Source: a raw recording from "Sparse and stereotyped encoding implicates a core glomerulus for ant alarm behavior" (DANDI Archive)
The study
The authors image odour-evoked calcium responses in the antennal lobe, the brain's first smell centre, of living clonal raider ants (Ooceraea biroi). They ask how alarm pheromones are represented across its glomeruli and how alike this is between individuals.

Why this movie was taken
It is one of many recordings in which ants received alarm pheromones, general odorants or paraffin oil (negative control), so that responses can be compared; it was not chosen for what it shows. A worker 98-104 days into adulthood expresses GCaMP6s in olfactory sensory neurons (ObirOrco-QF2, 15xQUAS-GCaMP6s), whose axons end in the glomeruli; signal brightens as calcium rises. The odour is the alarm pheromone 4-methyl-3-hexanol (12%), given from 2.3 to 7.3 s. Right antennal lobe, up lateral, right anterior, though the picture may be rotated or mirrored. Left: fluorescence, dim planes brightened. Right: rise over the first two volumes, black 0% or less to white +238%; falls are not shown. 40 volumes, about 1.2 s apart, 0 to 47.18 s; 0.385 µm per pixel. Each frame is a maximum projection of 8 of 33 planes (35-140 µm deep, 15 µm apart), so depth is lost and responses between planes can be missed. Sideways shifts were corrected, but bleaching and depth drift were not; movement can cause speckle, patches or bright edges at right.

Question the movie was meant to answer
Does calcium in the antennal lobe change around the odour pulse, and if so where, when and for how long?

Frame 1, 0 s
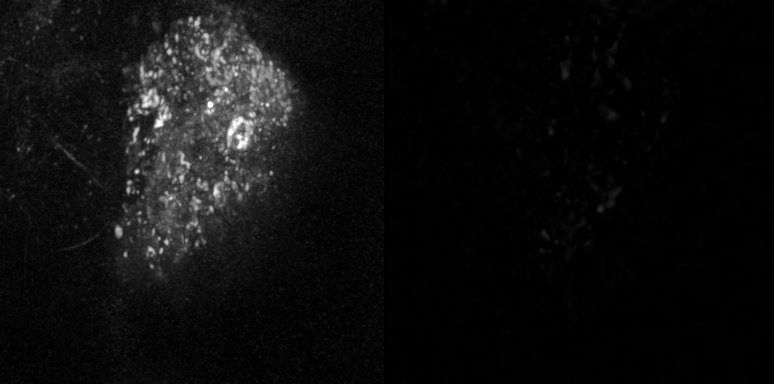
The olfactory sensory neurons filmed here carry smell from the ant's antenna into the right antennal lobe, where their axon terminals form glomeruli and pass the signal to projection neurons and local interneurons. From other work, clonal raider ants have about 500 glomeruli, and neurons using the same odorant receptor generally converge on one of them. When an odorant opens receptor–Orco channels, the neurons fire, and calcium enters their terminals and drives transmitter release. GCaMP6s reports that calcium, so the movie shows sensory input to the lobe rather than its output. The experiment asks which glomeruli 4-methyl-3-hexanol recruits, and for how long.

The lobe is now at rest, 2.3 s before the odour. Its terminals already fluoresce as a dense, granular neuropil, with a bright ring-like structure and a bright cluster near one edge. This unevenness probably combines GCaMP level, terminal density and resting calcium, so brightness alone does not mark an odour response. The rise map holds only faint, scattered patches, as expected when this volume helps define the baseline; small movements or spontaneous activity could produce them. No glomerulus yet stands out as active.

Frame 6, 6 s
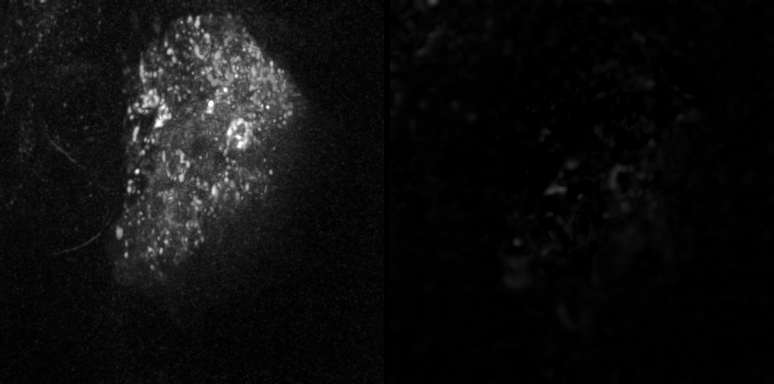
Almost four seconds into the pulse, 4-methyl-3-hexanol has not yet evoked a strong, sustained calcium rise in any sensory terminals visible here. The bright ring and the cluster near the lobe edge have lost roughly a tenth of their GCaMP6s signal since the start, so their high resting fluorescence did not foretell recruitment. Faint rises scattered through the middle and far end of the lobe are strongest near 4 s, then fade and reappear in a different pattern by 6 s.

A glomerulus driven by steady odour should stay raised in one place, because its receptor neurons converge there and GCaMP6s decays slowly. Most of these shifting streaks therefore fit small tissue movements better. One exception needs watching: at 6 s a faint crescent, about 12 µm long and raised by up to roughly 35%, appears in mid-lobe. One volume cannot separate it from movement, but a second recording of this ant with the same odour shows a crescent beginning at the same site and time, so it may be the first recruited group. A sparse or late response elsewhere, or one between planes, remains possible.

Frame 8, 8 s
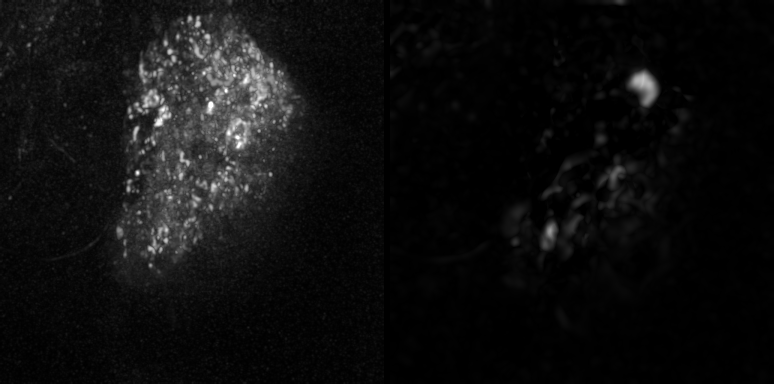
Separate groups of sensory terminals are now gaining calcium, realising the late response left open earlier. A compact, glomerulus-sized patch near the lobe margin, beside the bright ring, was silent at 6 s, rose by up to about 55% at 7 s and about 175% by 8 s, in the same place. Growth at a fixed site fits convergent axons of one receptor type (or a few neighbouring types) taking in calcium. The mid-lobe crescent first faintly seen at 6 s has roughly doubled, to about 80%, and a small far-end spot appears at 7 s and strengthens to about 130%. A second recording of this ant with 12% odour shows rises at all three sites at about this time, whereas 0.75% evokes no comparable pattern, so three glomeruli are probably responding to the odour.

The margin response begins within roughly the last second of the pulse and grows for at least a second beyond it. Two other ants given 12% also begin responding between about 6 and 8 s, so the lag is shared; odour travel to the antenna probably accounts for much of it, though a slow receptor response is possible.

The other curved streaks change shape while the bright ring and small mid-lobe ring become less distinct, so tissue movement explains those better. Most terminals show no clear recruitment.

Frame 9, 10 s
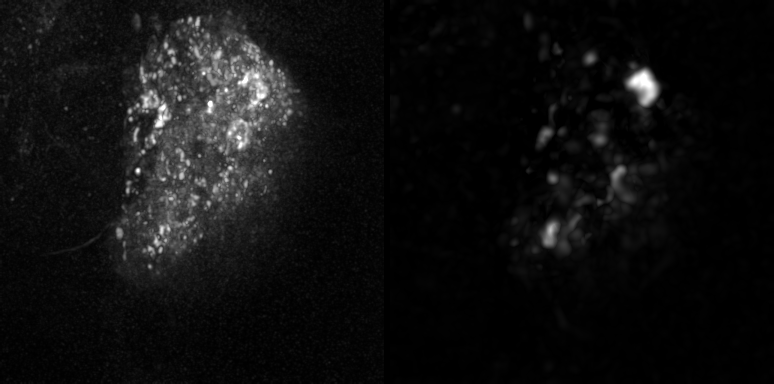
The main responding glomerulus is still gaining calcium about 2.4 s after the pulse should have ended. Its patch, now about 10 µm across, has reached the top of the rise scale within nearly the same outline, and it stands out in the raw GCaMP6s signal beside the bright ring. Slow indicator decay could hold a signal up, but would hardly keep raising it for this long, so the receptor neurons are probably still firing, perhaps on odour lingering at the antenna. The patch keeps its notched, crescent shape, perhaps because sensory axons can end mainly in a glomerulus's outer rim, as they do in hornets (PMC5469875).

The mid-lobe crescent strengthens too, its upper arm now raised by nearly 120%, and its C shape settles at the same site while the looser streaks around it change. The far-end spot also stays in place and strengthens. Both behave like weaker glomeruli recruited alongside the main one. Several other spots are new, including one near the opposite end of the lobe and one beside the bright edge cluster; a single volume leaves movement possible for these. Strong recruitment remains sparse, with no sign of calcium spreading across the lobe.

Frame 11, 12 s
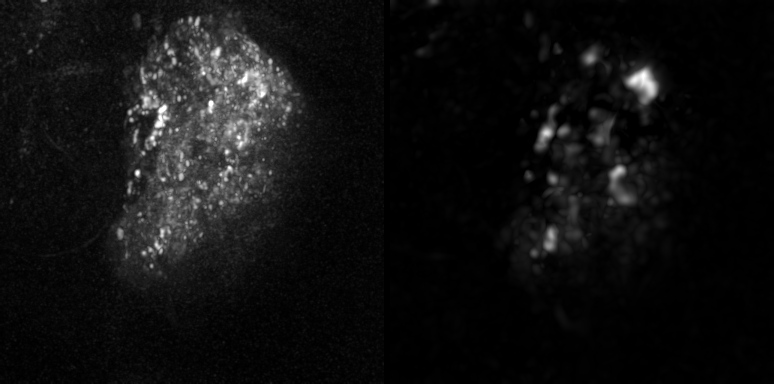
The main responding glomerulus stays strongly loaded with calcium nearly five seconds after the pulse should have ended, but it has stopped gaining. Its patch peaks at 11 s, then dims slightly and narrows by 12 s. Calcium clearance may be starting to outpace entry as receptor firing wanes. However, the bright ring softens and the granular texture shifts at 12 s, so a shift in depth could cause part of this dip.

The mid-lobe crescent keeps its position and C shape while its lower arm fills in, and it is still gaining, to about 175%, as the main glomerulus turns down. Its rise began no later than the main one, so this looks like a second glomerulus that accumulates calcium more slowly, again with terminals along its rim. The far-end spot persists at roughly its earlier strength.

Rises beside the bright edge cluster and the diffuse mid-lobe patches strengthen mainly at 12 s, with the softening, so they are less trustworthy.

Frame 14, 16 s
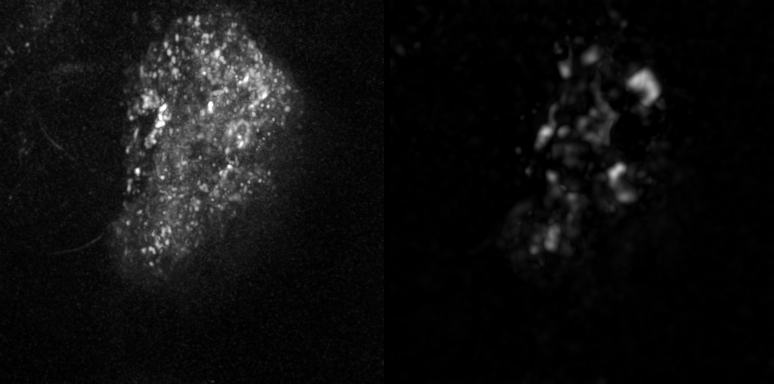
The main responding glomerulus is slowly losing calcium, about eight and a half seconds after the pulse should have ended. Its patch dims with each volume but keeps its place and notched crescent shape. The bright ring is sharply outlined again from 13 s while this decline continues, so a passing depth shift explains it less well than waning receptor firing. GCaMP6s alone should fall faster than this, so some calcium is probably still entering, perhaps because odour lingers at the antenna.

The mid-lobe crescent holds its C shape and is at its strongest, raised by about 175%, while the main patch has lost roughly a third of its peak. The two sites rose at nearly the same time but are separating in how long they stay loaded, as expected of two glomeruli whose receptor neurons keep firing for different times. The far-end spot fades more clearly.

The rise beside the bright edge cluster outlasts the softening at 12 s, weakening and partly recovering. A real slow response is possible, but a lasting displacement of those bright terminals could look the same. The branching mid-lobe streak and the near-end spot strengthen abruptly only at 16 s, as the small mid-lobe ring loses its shape, so movement is likelier there.

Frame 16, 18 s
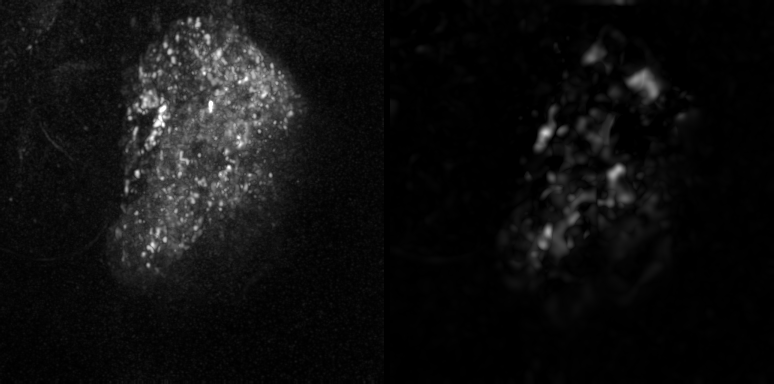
The main responding glomerulus keeps losing calcium gradually, more than ten seconds after the pulse should have ended. Its patch dims again at 17 and 18 s but keeps its notched crescent shape, so its terminals are probably shifting from weak, waning input towards rest.

The mid-lobe crescent also declines, but unevenly: its upper knot stays fairly strong while its lower arm fades. Neighbouring terminals could be clearing calcium at different rates, or two small glomeruli could be overlaid in the projection.

The ant's brain moves at 18 s, which limits this comparison. The small mid-lobe ring blurs, and new curved streaks appear suddenly across the far half of the lobe, along with a bright line at the image border, so these are not convincing new recruitment. The uneven far-end brightening falls in the same disturbed region.

The rise beside the bright edge cluster persists without clear decay, unlike the main glomerulus. That makes lasting displacement of those bright terminals somewhat likelier, though a slow response remains possible. The branching mid-lobe streak weakens, consistent with movement.

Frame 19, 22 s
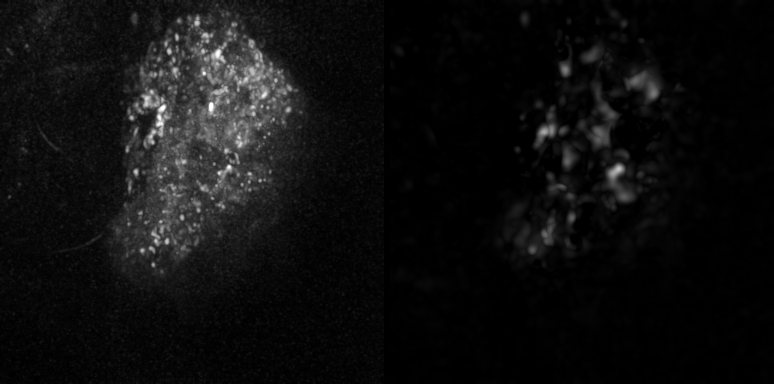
The main responding glomerulus is still drifting back towards rest, about 14.5 seconds after the pulse should have ended. Its patch keeps its notched crescent but dims a little more by 21 and 22 s, so its terminals are still losing calcium slowly, probably as input from the antenna fades. From its peak, its rise has halved roughly every six seconds, far slower than GCaMP6s itself.

The far-half streaks largely vanish by 19 s, as brief movement would predict. The lobe does not stay still, however: by 21 s the small mid-lobe ring has lost its shape, while a tiny beaded ring next to the crescent has come into sharp view. The crescent's lower arm dips at 19 s and refills by 22 s around a fairly steady upper knot. That weakens my idea at 18 s that neighbouring terminals clear at different rates: a depth shift probably hid the arm. The crescent remains well raised, holding its calcium longer than the main glomerulus, although a new arc along the adjacent ring shows that displacement contributes here too.

The rise beside the bright edge cluster weakens and breaks up with the same shift, favouring displaced terminals. The branching mid-lobe streak builds from 19 s, but as the small ring disappears, so slow drift is likelier than late recruitment.

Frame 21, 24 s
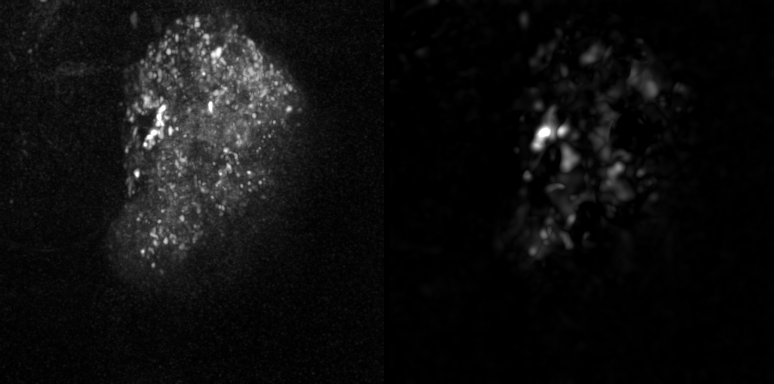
The antennal lobe has probably shifted in depth again, so the strongest change now is better explained by displaced terminals than by new odour input. The rise beside the bright edge cluster grows a little at 23 s and jumps to the top of the scale at 24 s, almost 17 seconds after the pulse should have ended. In the raw GCaMP6s signal, the cluster's inner limb brightens by roughly 40% as its upper part dims. A companion spot and a triangular wedge beside it strengthen in the same volume, as structures entering the sampled planes together would. A spontaneous or very late calcium rise in those terminals cannot be excluded; persistence after the lobe settles would support it.

The main responding glomerulus holds nearly steady at 23 s, then dims at 24 s and its notched crescent breaks up. Continued calcium clearance fits the longer trend, but the change of shape probably includes movement. The mid-lobe crescent weakens from 23 s, lower arm first, as it did during the shift at 18 s, so true decay is uncertain. The branching mid-lobe streak fades too, supporting drift over late recruitment.

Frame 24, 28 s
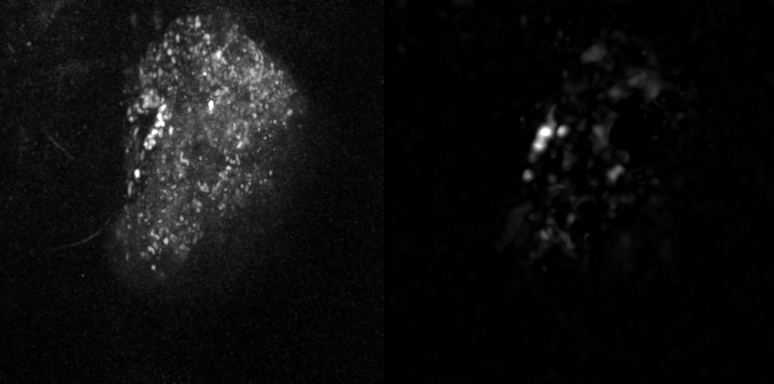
The terminals beside the bright edge cluster keep their strong rise after most of the 24 s disturbance has cleared, about 20.5 seconds after the pulse should have ended. The rise spreads along the cluster's inner limb at 25 s, then holds its elongated shape, with a smaller companion spot, and weakens only slightly by 28 s. Meanwhile the wedge fades and the small mid-lobe ring partly regains its shape from 27 s, so brief movement is not what holds the rise up. That persistence is what I said would favour real calcium, so a spontaneous or very late rise gains some ground. A lasting depth shift still explains it at least as well: these terminals were already bright, and the inner limb itself is now a longer structure than at the start.

The main responding glomerulus is now only weakly raised, consistent with its terminals approaching rest as odour-driven input fades. The mid-lobe crescent keeps its upper knot while its lower arm nearly disappears. The arc on the adjacent ring persists, so displacement still contributes there. The branching streak lengthens at 25 s and then shrinks, as movement would predict. No lobe-wide recruitment follows.

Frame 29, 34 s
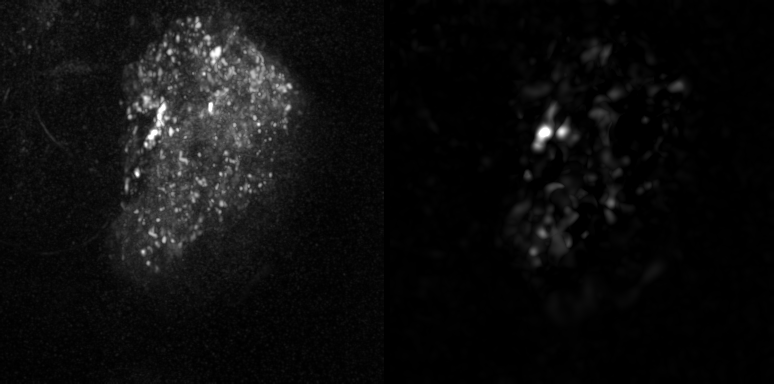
The odour-driven calcium response has largely ended, about 27 seconds after the pulse should have stopped. The main responding glomerulus no longer stands out as a notched crescent, so its terminals are probably close to rest, although shifting patches around it hide the final decay. The mid-lobe crescent's upper knot also dims through 31 s, then merges into a long, changing streak at 33 and 34 s. Its late course therefore cannot be separated from movement.

The terminals beside the bright edge cluster stay near the top of the rise scale. Their elongated rise slowly shortens from its lower end, while the companion spot holds and even strengthens slightly. The rise stays steady while the fine curved structure trailing from the lobe's far end fades, a sign of continuing depth drift. That mildly favours sustained calcium entry, but a stable displacement of bright terminals remains just as plausible.

One curved streak appears at 30 s and is gone by 31 s, and fresh arcs fill the far end at 34 s, again fitting movement rather than recruitment.

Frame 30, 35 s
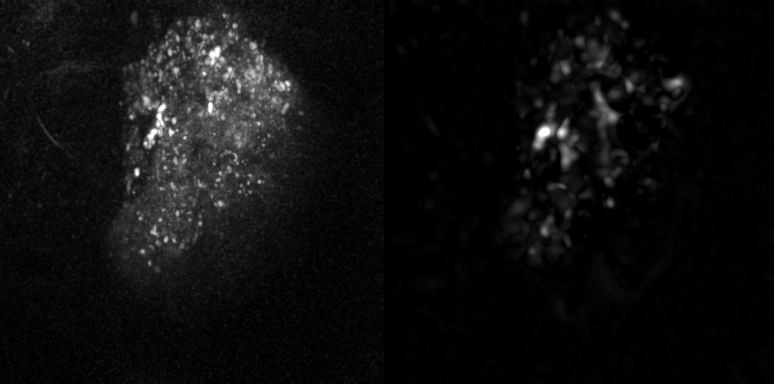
The lobe has probably moved again, so the many new rises at 35 s are poor evidence of a second wave of receptor firing, some 28 seconds after the pulse should have ended. Patches appear across its middle and near half within one volume: the long mid-lobe streak sharpens into a branched line, the wedge next to the companion spot returns, and a margin patch gains a curved tail. The granular raw GCaMP6s texture changes too, the small mid-lobe ring loses its shape, and the far-end arcs from 34 s partly fade, as expected if different terminals enter the sampled planes. A spontaneous, brain-wide change in input is possible, but should fill whole glomeruli rather than draw edges.

The terminals beside the bright edge cluster and their companion spot barely change through this. That mildly favours sustained calcium over displacement, although the brightest part is at the top of the scale, where small changes would be hidden.

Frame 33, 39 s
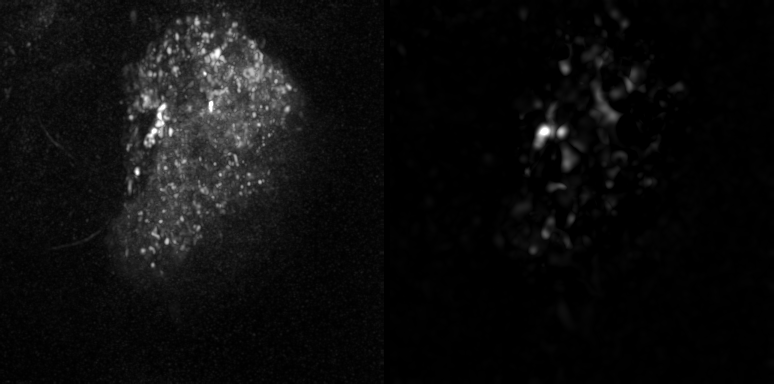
The antennal lobe still shows no second wave of odour input, and the scattered rises from 35 s now look even more like movement. They persist or strengthen slightly at 36 s, then most dim together at 38 s, within about a volume, as the small mid-lobe ring regains its shape. The mid-lobe branched line blurs at 38 s but has its upper part back at 39 s, and the wedge below the companion spot narrows and then refills. Receptor firing and slow GCaMP6s decay would hardly produce such a synchronous drop and partial return, whereas terminals passing out of and back into the sampled planes would. A thin curved structure reappears outside the lobe's far end at 39 s, which supports a depth shift.

The terminals beside the bright edge cluster stay near the top of the scale, more than 31 seconds after the pulse should have ended. Their lower tail shortens at 38 s and returns at 39 s, so movement shapes at least the rim of this rise. Its stable core could still reflect sustained calcium or lasting displacement.

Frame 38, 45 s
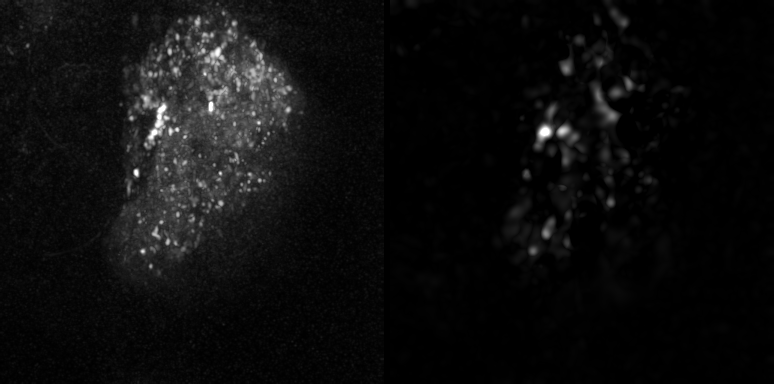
The antennal lobe is probably still moving in and out of the sampled planes, with no sign of renewed odour input about 38 seconds after the pulse should have ended. The mid-lobe branched line fades at 40 s, returns at 41 s, nearly vanishes at 42 s, and is back in the same shape by 44 s. The wedge below the companion spot also drops at 42 s and recovers at 44 s, but it peaks at 40 to 41 s and shrinks again at 45 s. GCaMP6s rarely falls and recovers so fast, and the small mid-lobe ring is clearest just when the branched line is faintest, so repeated small brain displacements, perhaps from muscle contraction or haemolymph pumping, fit better.

The terminals beside the bright edge cluster stay near the top of the scale even at 42 s, so brief movement cannot explain their core. Lasting displacement or sustained calcium still could. A patch close to the site of the earlier far-end spot strengthens by 44 s and holds at 45 s, but it also rose at 40 to 41 s and dropped at 42 s, so it follows the same motion rather than a new recruitment. The main responding glomerulus shows no recognisable crescent.

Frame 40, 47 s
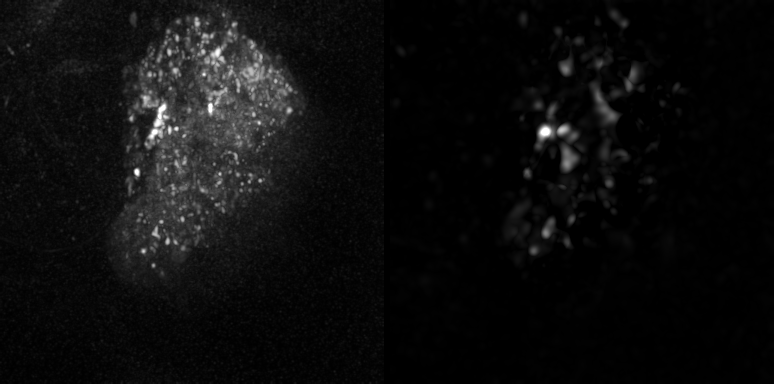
The antennal lobe ends the recording without convincing renewed odour input, almost 40 seconds after the pulse should have ended. The wedge below the companion spot refills at 46 s and widens at 47 s, regaining territory it has lost and recovered before, while a nearby mid-lobe spot fades. A patch at the edge of the main glomerulus's former site returns at 46 s and holds, after coming and going in the preceding volumes, and a curved structure outside the lobe's far end sharpens at 46 s and then fades. Changing depth explains these mixed gains and losses better than receptor firing.

The terminals beside the bright edge cluster stay near the top of the scale to the end, leaving lasting displacement and sustained calcium unresolved.

Overall, the strongest response to 4-methyl-3-hexanol is one glomerulus-sized group of sensory terminals that rose around odour offset, peaked at about 11 s and declined over roughly 20 seconds. The mid-lobe crescent is very probably a second responding glomerulus, with as early an onset and a slower decay, because a second 12% recording of this ant shows it at the same place and time. The far-end spot is a likely third, though movement contaminates its later course.

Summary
Olfactory sensory neurons carry odour signals from the antenna to antennal-lobe glomeruli, where calcium entry drives transmitter release onto projection neurons and local interneurons. GCaMP6s here reports calcium in the sensory terminals, the input side. Before the odour, the terminals glowed unevenly without clear activity, and through most of the 2.3-7.3 s pulse none showed a strong rise. A mid-lobe crescent began faintly at 6 s. At about 7 s one glomerulus-sized group near the lobe margin, about 10 µm across, and a small far-end spot began to gain calcium. The margin group peaked around 11 s, above the +238% display limit, fell by half about every six seconds and was no longer recognisable by about 34 s. The crescent peaked at 12-16 s, near +175%, and declined more slowly. The far-end spot was strongest at 10-13 s and weakened through 28 s. Later, brain movement dominated: patches appeared, vanished and returned together, notably at 18, 24 and 35-45 s. Terminals beside the bright edge cluster rose from 10-12 s, strongly from 24 s, and stayed high to the end, for unresolved reasons.

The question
Yes, calcium changes around the odour pulse, in a few places. It very probably rose in one glomerulus near the lobe margin, from about 7 s, with its peak at 11 s and most of its decline done by 24 s, and in a second, the mid-lobe crescent, from 6-7 s to about 30 s. A third, the far-end spot, is likely. A second recording of this ant at 12% shows rises at all three sites with similar onsets, and a recording at 0.75% shows no such pattern, so movement alone is a poor explanation and the odour is the likely cause. Two other ants given 12% also respond sparsely, with the strongest patch near the same margin. Most of the lobe showed no convincing response, but wide plane spacing could hide some, and the comparison did not include a paraffin oil control. The far-end spot's late course and the edge-cluster rise cannot be separated from drift.

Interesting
1. The responses start late in the pulse or at its end and outlast it by many seconds, and the other 12% recordings share this lag. Delayed or lingering odour could explain it, as could slow receptor neurons. I am fairly sure of the timing, but not of the cause. Measuring odour at the antenna with a photoionisation detector, while varying pulse length, would separate them.

2. The crescent and the margin glomerulus start almost together, yet the crescent holds its calcium longer, with a half-decay of roughly ten seconds against six. In the repeat recording it is also the slower of the two. Its receptor neurons may be more sensitive to the last traces of odour, or slower to stop firing. I am moderately confident of the difference; a dilution series with denser planes would test the reason.

3. The bright resting ring is not lost abruptly. It dims gradually from the first volumes, remains visible at 22 s, and is almost gone by the end. It also dims in the repeat, and less at 0.75%. Because the fall starts before the odour, bleaching and slow depth drift are likelier than inhibition. A calcium-insensitive red marker and a map of decreases would test it.

4. The terminals beside the edge cluster stay raised from 24 s, even when neighbouring patches drop at 42 s. In the repeat a weaker rise near this site faded before the end. This could be sustained spontaneous activity or stable displacement, and I cannot choose between them. The same red marker would distinguish them, and paraffin oil or no-odour trials would show whether it depends on odour.

